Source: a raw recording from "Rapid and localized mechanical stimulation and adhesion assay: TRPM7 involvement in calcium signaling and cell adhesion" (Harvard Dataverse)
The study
The authors vibrate the gel beside human umbilical vein endothelial cells (HUVECs) with a glass probe and image intracellular calcium. One series varies gel coating; the other compares siRNA against the channel TRPM7 with non-targeting siRNA.

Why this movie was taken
It is one of many single-field recordings made to compare conditions, here the non-targeting siRNA control (given 2 days earlier, per file name). The cell is on fibronectin-coated 20 kPa polyacrylamide at 37 C. Left: DIC. Right: same field, YPet/ECFP ratio of the Cameleon calcium sensor (higher = more calcium), log colour scale: blue <=1.5, cyan 2.0, green 2.7, yellow 3.7, red >=5. Brightness follows sensor fluorescence; colour in dim areas is unreliable. 40x widefield; pixel size not recorded (about 0.4 µm, inferred). 22 frames, unevenly spaced: every 30 s from 0 to 180 s (frames 1-7), then 255, 261, 267, 273, 279, 287, 295 s (frames 8-14), then every 30 s to 535 s. The stimulus falls in the 180-255 s gap; the probe was set about 6 µm from the cell edge, vibrated briefly (about 207 Hz) and lifted. The vibration is not filmed and the probe position is not logged. Fluorescence was smoothed and background-subtracted, without bleach or drift correction.

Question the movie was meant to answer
Does the calcium ratio differ before and after the stimulus, and if so where and for how long?

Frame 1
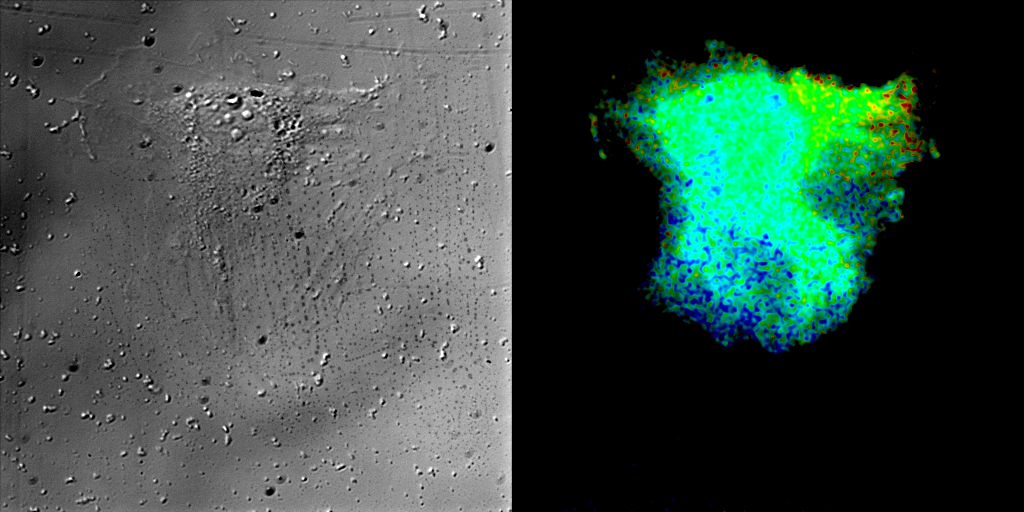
This is a single endothelial cell gripping a soft gel through integrins bound to fibronectin, which link the gel to its contractile actin network. Gel strain can therefore pull on the cell's adhesions, cytoskeleton and membrane. In earlier work on HUVECs with this vibrating probe, strain let calcium in through stretch-activated channels, and PLC and IP3 then triggered ER release that carried the rise across the cell (PMC3203865), while SERCA and plasma-membrane pumps return cytosolic calcium to its low resting level. The Cameleon reports this balance: calcium-bound calmodulin folds onto its partner peptide, raising FRET from ECFP to YPet. With non-targeting siRNA, TRPM7 should still be present, so this cell supplies the control response to vibration.

For now the cell is unstimulated and well spread. Its thick, granular, vacuole-bearing body lies near a straight edge drawn between two extended corners, probably under tension; a thin membrane veil reaches beyond this edge near one corner, and a broad thin lamella fans out on the opposite side. Calcium looks basal and fairly even through the body, with a ratio of about 2.0-2.7. The other corner reads higher, about 2.7-3.7, which could be locally raised calcium or a ratio bias in thin cytoplasm; its speckled highest values are unreliable. The low readings in the dim outer lamella are equally uncertain. One frame cannot show whether this pattern is stable, so the pre-stimulus frames must set the baseline.

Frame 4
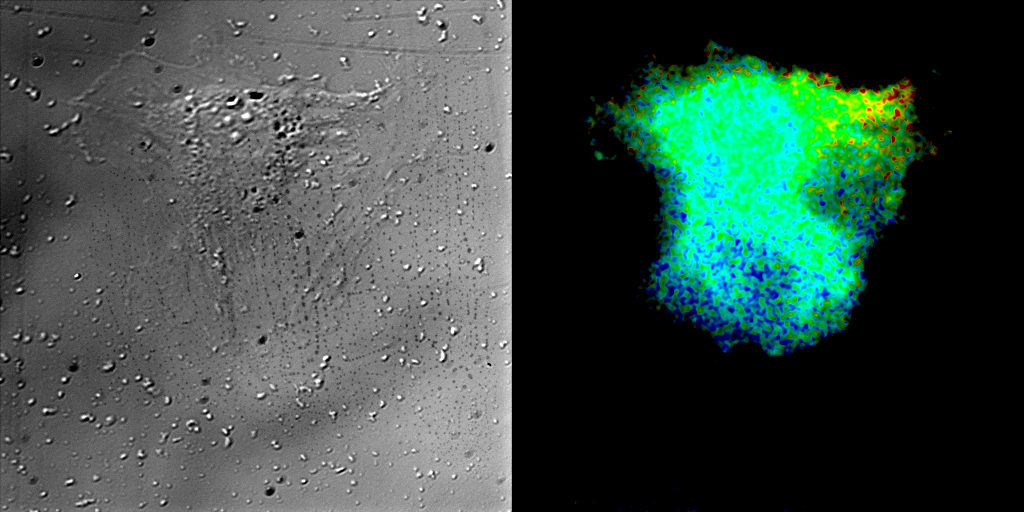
The cell is holding its resting calcium, with leak into the cytosol and removal by pumps probably near balance. Across its body the Cameleon ratio stays at about 2.2-2.3, with no wave or cell-wide spike. These are still pre-stimulus frames; this one falls at 90 s on the recording schedule.

The high corner is not steady. Averaged over its tip region, its ratio reads about 3.0 twice, dips to 2.7, then climbs to 3.5 in the current frame. The swing covers the outer arm together, well beyond the variation of other equally dim parts of the cell, so pixel noise is unlikely. Thickness or focus is also a poor explanation: the sensor signal there barely changes during the climb, and the main DIC focus shift came between the first two frames, when the corner held still. A local calcium flicker is therefore plausible; in fibroblasts, membrane tension can activate TRPM7 and produce such flickers (PMC4197629). Nothing here identifies the channel.

The cell stays well spread. Its taut edge beside this corner bows slightly inward, so tension there may be pulling the membrane in. The thin, sensor-containing veil persists beyond the edge near the other corner.

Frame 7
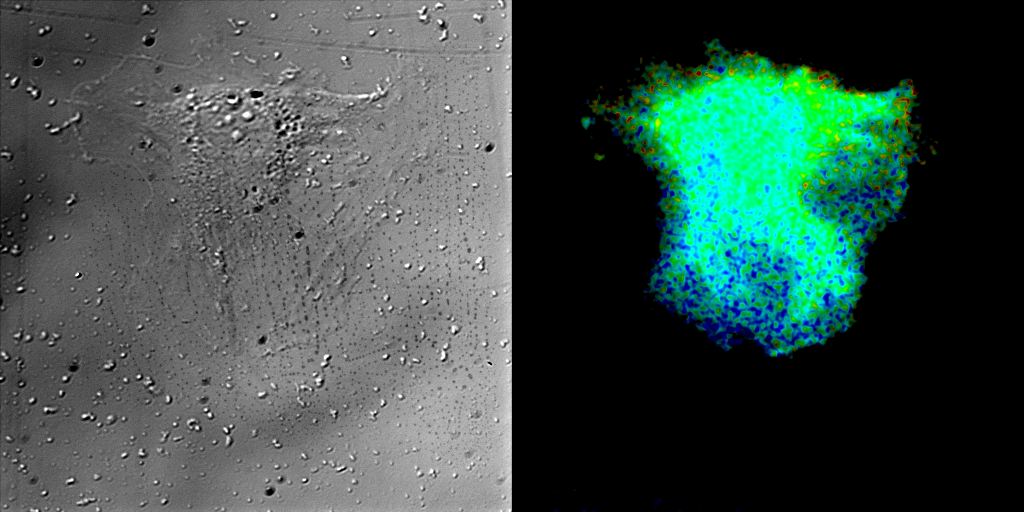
The cell ends its baseline period still at rest. Its body holds a ratio of about 2.2 through all these frames, with no wave or drift, so leak and pumping still appear balanced. By the recording schedule this is the 180 s frame, the last before vibration.

The corner arm keeps flickering. Its ratio falls from 3.5 to 2.7, rises to about 3.3, then drops to about 2.5 in the current frame. The swings are largest at the corner, fade along the arm, and reach the near flank of the body only weakly, as expected if calcium enters or is released near the tip and is buffered or pumped away. Sensor signal in the arm changes little during the last rise and fall, which argues against thickness or focus as the whole cause, although 30 s sampling cannot resolve each event.

The arm's taut edge continues to bow inward, by roughly 1.5 µm since the second frame if a pixel is 0.4 µm, so the flickering site is also a slowly retracting one. Local calcium could be feeding contraction there, but the movie does not test that. A later rise confined to this arm must exceed these swings to count as a response, whereas the steady body gives a cleaner test.

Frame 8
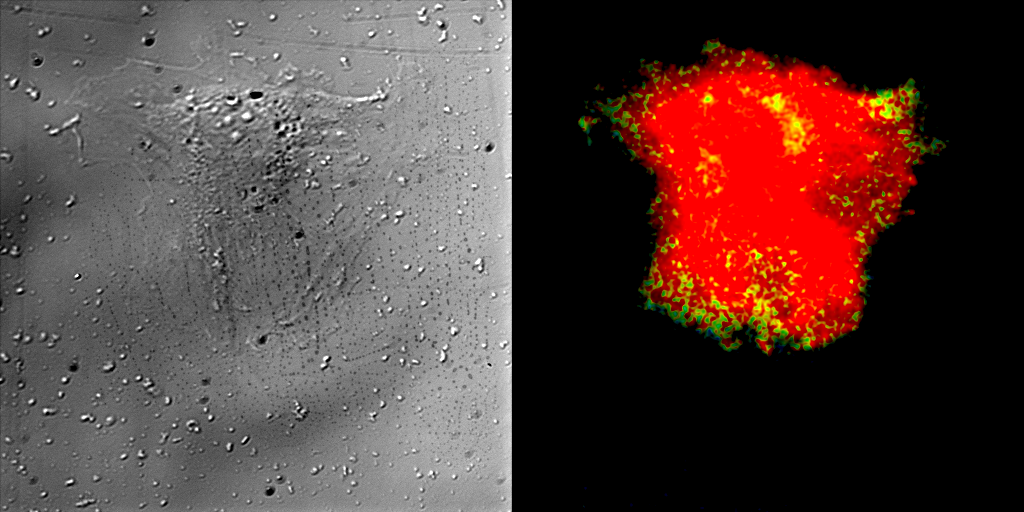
The endothelial cell has gone from rest to a cell-wide calcium rise. Over its body the Cameleon ratio climbs from about 2.2 to 5 or more, the top of the scale, so the true peak is unknown. This is the 255 s frame on the recording schedule, the first after vibration, and the rise far exceeds baseline swings.

Gel strain probably opened stretch-activated channels, with ER release amplifying entry; in other HUVECs a global response needed external calcium, PLC and ER stores (PMC3203865), but this frame cannot separate the steps. The rise is already global, so its origin and spread were missed. The lamella shares it fully, more than doubling from its lower baseline. The formerly flickering corner rises less, to about 3.5-4.7. Two patches over vacuole-rich and granular cytoplasm are also lower, near 4; they read slightly low at rest, so part of that is a standing bias.

The far lamella margin has pulled back into two scalloped notches, locally by about 7 µm if a pixel is 0.4 µm, leaving thin strands on the gel, although brighter sensor should make the margin look wider. Calcium-driven myosin contraction or adhesions torn by the strain could do this. Retained sensor argues against gross rupture; a small, resealing membrane wound remains possible.

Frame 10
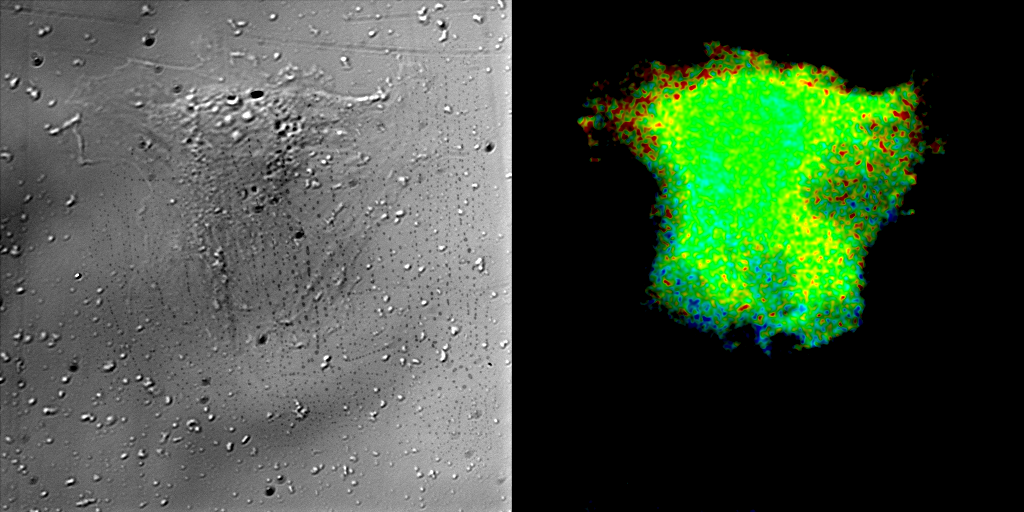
The endothelial cell is now clearing its calcium load quickly: removal has overtaken entry and release. By the recording schedule only 12 s have passed (255 to 267 s), yet the body falls from a ratio of 5 or more, through about 4.1-4.4, to about 2.7, close to its pre-stimulus range. In the second 6 s step about three quarters of the remaining excess disappears, a half-time near 3 s. The true peak remains hidden by the scale.

Recovery is not uniform. Relative to their own resting values at 267 s, the body is about 22% high, the lamella about 30-35% and the veil-side flank about 40%, a lag of only 2-3 s. In the dim veil-side process the ratio and sensor signal are still rising at 261 s while the body falls, so calcium may have reached or entered that rim later. The cytoplasm toward the formerly flickering corner keeps pace with the body; it only looks slow because its resting ratio is higher. The two organelle-rich patches stay lowest, partly because they start lower, so faster SERCA or mitochondrial uptake there is only weakly supported.

The far lamella margin keeps retracting, its notches deepening between strands that are probably retraction fibres still anchored by adhesions. Rapid recovery argues against a persistent membrane leak, but does not identify the channel that opened.

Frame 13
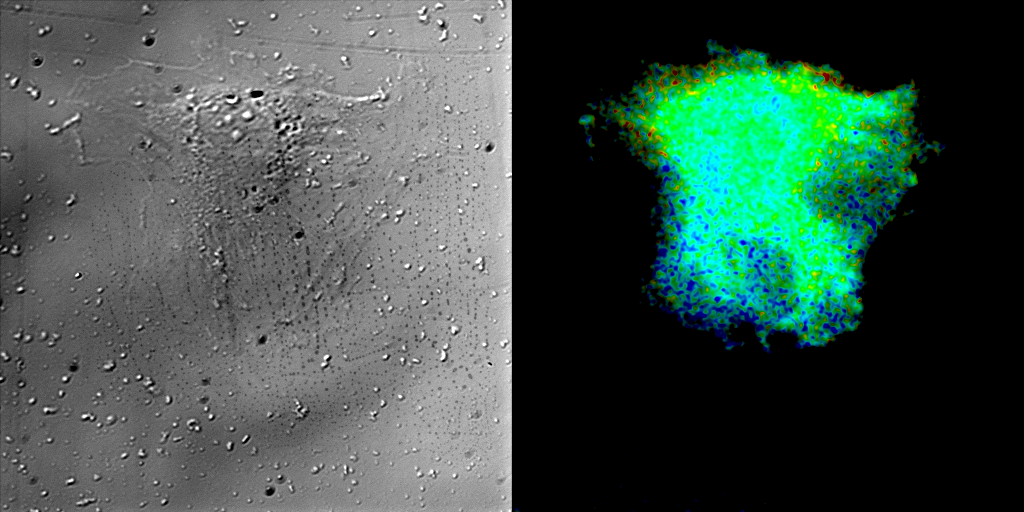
The endothelial cell has finished clearing the calcium load: entry and removal are probably balanced again near resting calcium. By the recording schedule this interval runs only from 267 to 287 s. The body's Cameleon ratio drops from about 2.7 to 2.3 within the first 6 s, about 5% above rest, and then settles within 2% of its baseline by 279 s. That shape fits pumps slowing as calcium nears rest, though the sensor's nonlinear response and response time prevent reading true removal rates from it.

The lagging lamella also comes within a few percent of its own resting ratio by 287 s; only the veil-side flank still reads slightly high, in noisier cytoplasm. The formerly flickering corner settles near 2.4 and shows no new flicker at this faster sampling. No second rise or elevated plateau appears, so any ER release or store-operated entry was not visibly sustained.

The far lamella margin stops pulling back at about the time calcium reaches rest. It has lost roughly a quarter of its pre-stimulus area and keeps thin strands across the notches, which suggests that adhesions at their tips still hold. That timing fits a calcium-driven contraction that has ended, but elastic recoil after adhesions were torn by the strain would look similar. Meanwhile the veil on the opposite side now covers slightly more gel than before vibration.

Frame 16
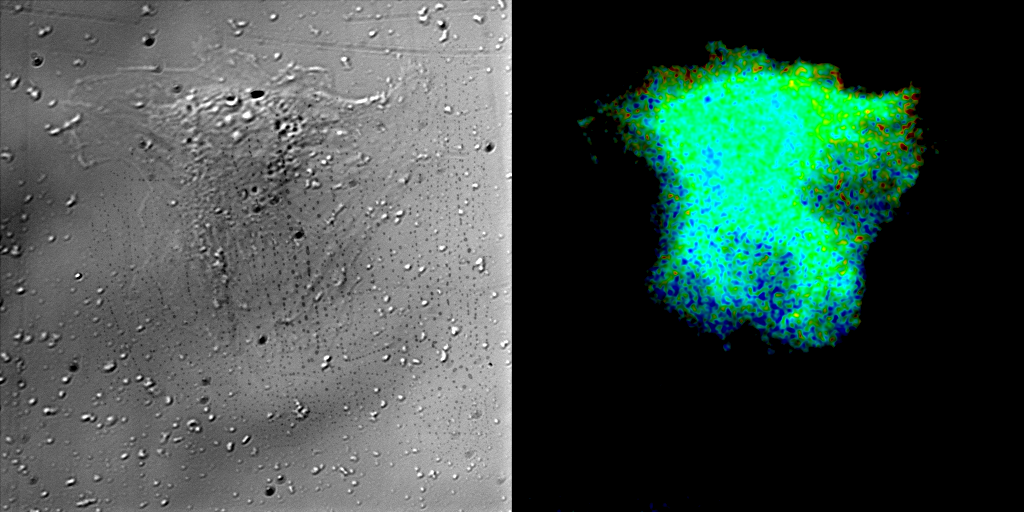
The endothelial cell is holding its restored resting calcium, with leak and pumping probably back in balance. On the recording schedule this interval runs from 287 to 355 s. The body stays at about 2.2-2.3 in every frame, with no second rise, wave or plateau. The stimulus therefore left a single short transient, with no sign so far of the repeated ER-driven oscillations seen in some stimulated endothelial cells. Brief events between 30 s samples could still be missed.

The cytoplasm beside the body, toward the formerly flickering corner, remains slightly higher, at about 2.4-2.6. It was already higher before vibration, at about 2.5-2.8, so this is a standing difference or ratio bias and not unfinished clearance. The corner itself stays at about 2.4-2.6 in these frames and does not repeat its pre-stimulus climbs to 3 or more. Its flickering may have quietened after the transient, though three frames are few and calcium entry there is not measured directly.

At the far lamella margin the strands across the notches thin out and the retracted edge begins to smooth, regaining a little ground. The cell is probably withdrawing its retraction fibres and rebuilding a lamellar edge now that calcium is low. Sensor is retained elsewhere, consistent with an intact membrane.

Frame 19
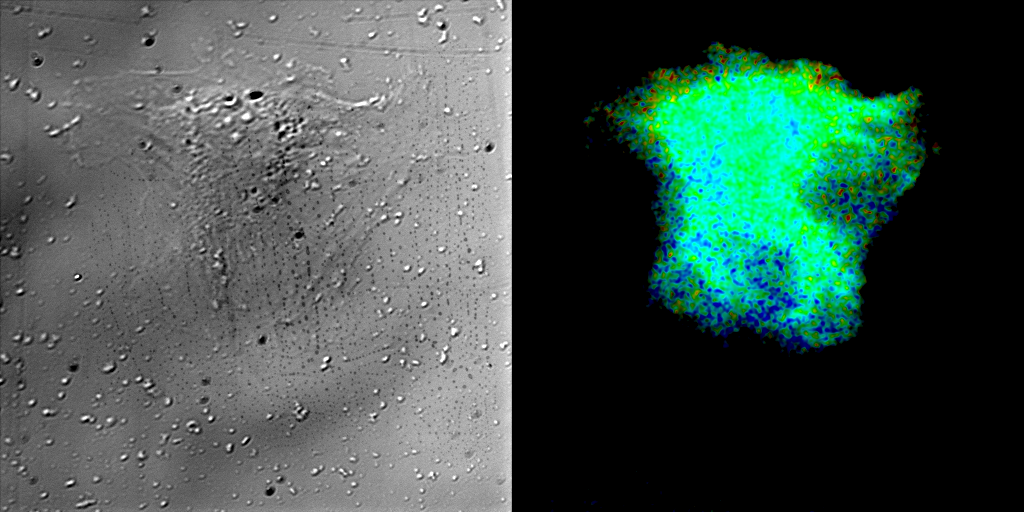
The endothelial cell stays at rest, with calcium leak and removal probably still balanced. This interval covers 355 to 445 s on the recording schedule, and the body's Cameleon ratio remains about 2.2 in every frame. With no second rise, wave or slow climb three minutes after the transient was first seen, the cell shows no sign of lasting entry or ER-driven oscillation, although a brief event between 30 s samples could be missed.

The cytoplasm beside the body holds at about 2.5, no closer to the body than before, which supports a standing difference. The corner beyond it stays near 2.4, so its pre-stimulus flickering has still not returned.

That corner is nevertheless changing shape. The taut edge of its arm has resumed bowing inward and the tip is losing sensor signal, while the lamella beneath the arm keeps a steady signal. The arm is probably being drawn in by tension along this edge as adhesions near its tip yield. Because the edge moves without flickers seen at this sampling, repeated calcium pulses do not seem necessary for it. The veil between the body and this arm edges outward over the same frames, and the notched far margin is smoother, so the cell is redistributing its edge at resting calcium.

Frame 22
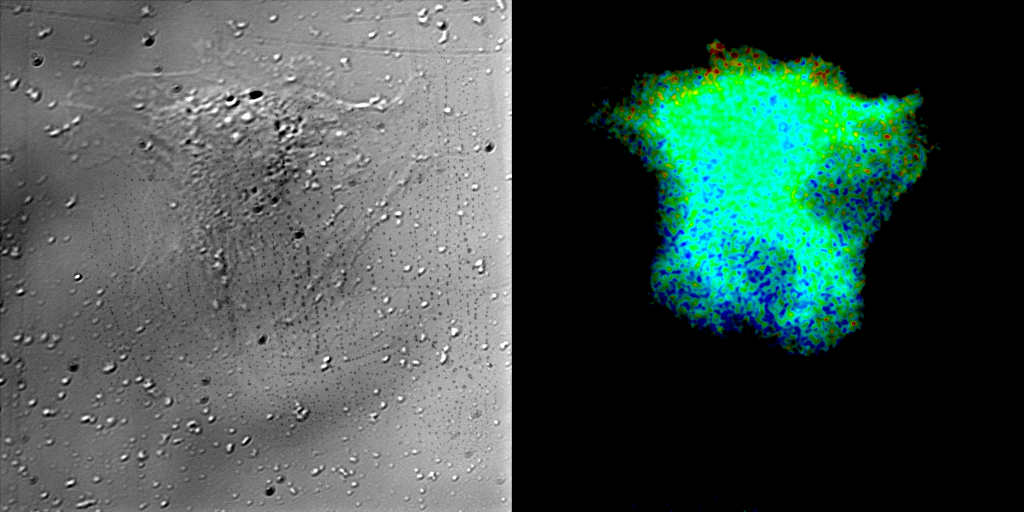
The endothelial cell ends the recording at rest, with calcium leak and pumping probably still balanced. From 445 to 535 s on the recording schedule, its body holds a Cameleon ratio of about 2.2, with no second rise or wave between samples 30 s apart. The answer for this cell is therefore one cell-wide transient, first seen at 255 s, within about 5% of the body's baseline by 273 s and fully settled by 279 s, and not visibly repeated. Its onset, origin and true peak remain unseen.

The cytoplasm beside the body stays slightly higher, as it was before vibration. The corner beyond it remains near 2.3-2.5, without the climbs above 3 seen at baseline. Its arm keeps retracting: the taut edge bows farther inward, by about 2.5 µm since the transient ended if a pixel is 0.4 µm, and the tip fades, while the neighbouring veil spreads outward. A rise in the veil's speckled ratio in the last frame lies in dim cytoplasm and does not show a calcium change.

The far lamella margin has smoothed over but has not regained its pre-stimulus extent. The cell thus keeps its membrane and most of its spread area, but not an unchanged outline. Whether TRPM7 carried the response requires comparison with the knockdown cells.

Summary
This endothelial cell grips a fibronectin-coated gel through integrins linked to contractile actin, so gel strain can load its adhesions, cytoskeleton and membrane. From 0 to 180 s on the recording schedule, calcium leak and pumping looked balanced: the body held a Cameleon ratio of about 2.2-2.3, while one corner arm flickered between about 2.5 and 3.5. At 255 s, the first frame after vibration, calcium was high across the cell, with the body at 5 or more. Strain probably opened stretch-activated channels, with ER release spreading the signal, as in other HUVECs under this stimulus (PMC3203865), but the onset was not filmed.

Removal then dominated, probably through SERCA and plasma-membrane pumps, with a half-time near 3 s in the sensor ratio. The body fell to about 2.7 by 267 s, 2.3 by 273 s and its baseline by 279 s; the lamella and veil-side flank lagged by 2-3 s. The body stayed at rest to 535 s, without visible oscillation or plateau. During the transient the far lamella margin retracted into notches, then smoothed without full recovery. The cell kept its sensor, which argues against gross rupture, though a small wound that resealed remains possible.

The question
The movie answers partly. The ratio clearly differs between the last pre-stimulus frame (frame 7, 180 s) and the first post-stimulus frame (frame 8, 255 s), and the rise spans the whole cell, far beyond baseline swings; the corner arm rises least. Frames 9-12 (261-279 s) show the body's return to baseline, the lamella follows by 287 s (frame 13), and frames 14-22 show no repeat. The visible elevation therefore lasted about 18-24 s after 255 s, but total duration is unknown. Starting site, spread and true peak are hidden by the gap and scale limit. The size of this response is not typical of all controls: of three other non-targeting recordings, two rose only from about 2.3 to 2.4-2.5 in their brighter cytoplasm and one showed no immediate rise. One cell without a sham stimulus cannot firmly prove cause or test TRPM7.

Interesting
First, the far lamella margin pulled back while calcium was high, leaving strands that are probably retraction fibres, and stopped when calcium reached rest. Calcium-driven myosin contraction could explain this, as could adhesions torn by the gel strain. Confidence is high for the retraction and low for its cause. An adhesion marker, myosin inhibition and a logged probe position would separate them.

Second, one corner arm flickered before stimulation, rose less than the body at 255 s, and did not visibly flicker afterwards. Its swings exceeded those of equally dim regions and were not matched by sensor brightness, so local calcium entry under tension is plausible, with moderate confidence in the swings and low confidence in the mechanism. Its taut edge crept inward both before and after, so flickers seem unnecessary for that retraction. Fast TIRF imaging with a membrane-targeted sensor, with and without external calcium or myosin inhibition, would help.

Third, recovery was uneven. The veil-side rim still read high or rising at 261 s while the body fell, and the lamella trailed the organelle-rich body. Late arrival of calcium, or faster ER and mitochondrial uptake in the body, could produce this. Confidence is low: the rim is dim, and the organelle-rich patches read low even at rest. Imaging through the stimulus and blocking SERCA or mitochondrial uptake could test it.

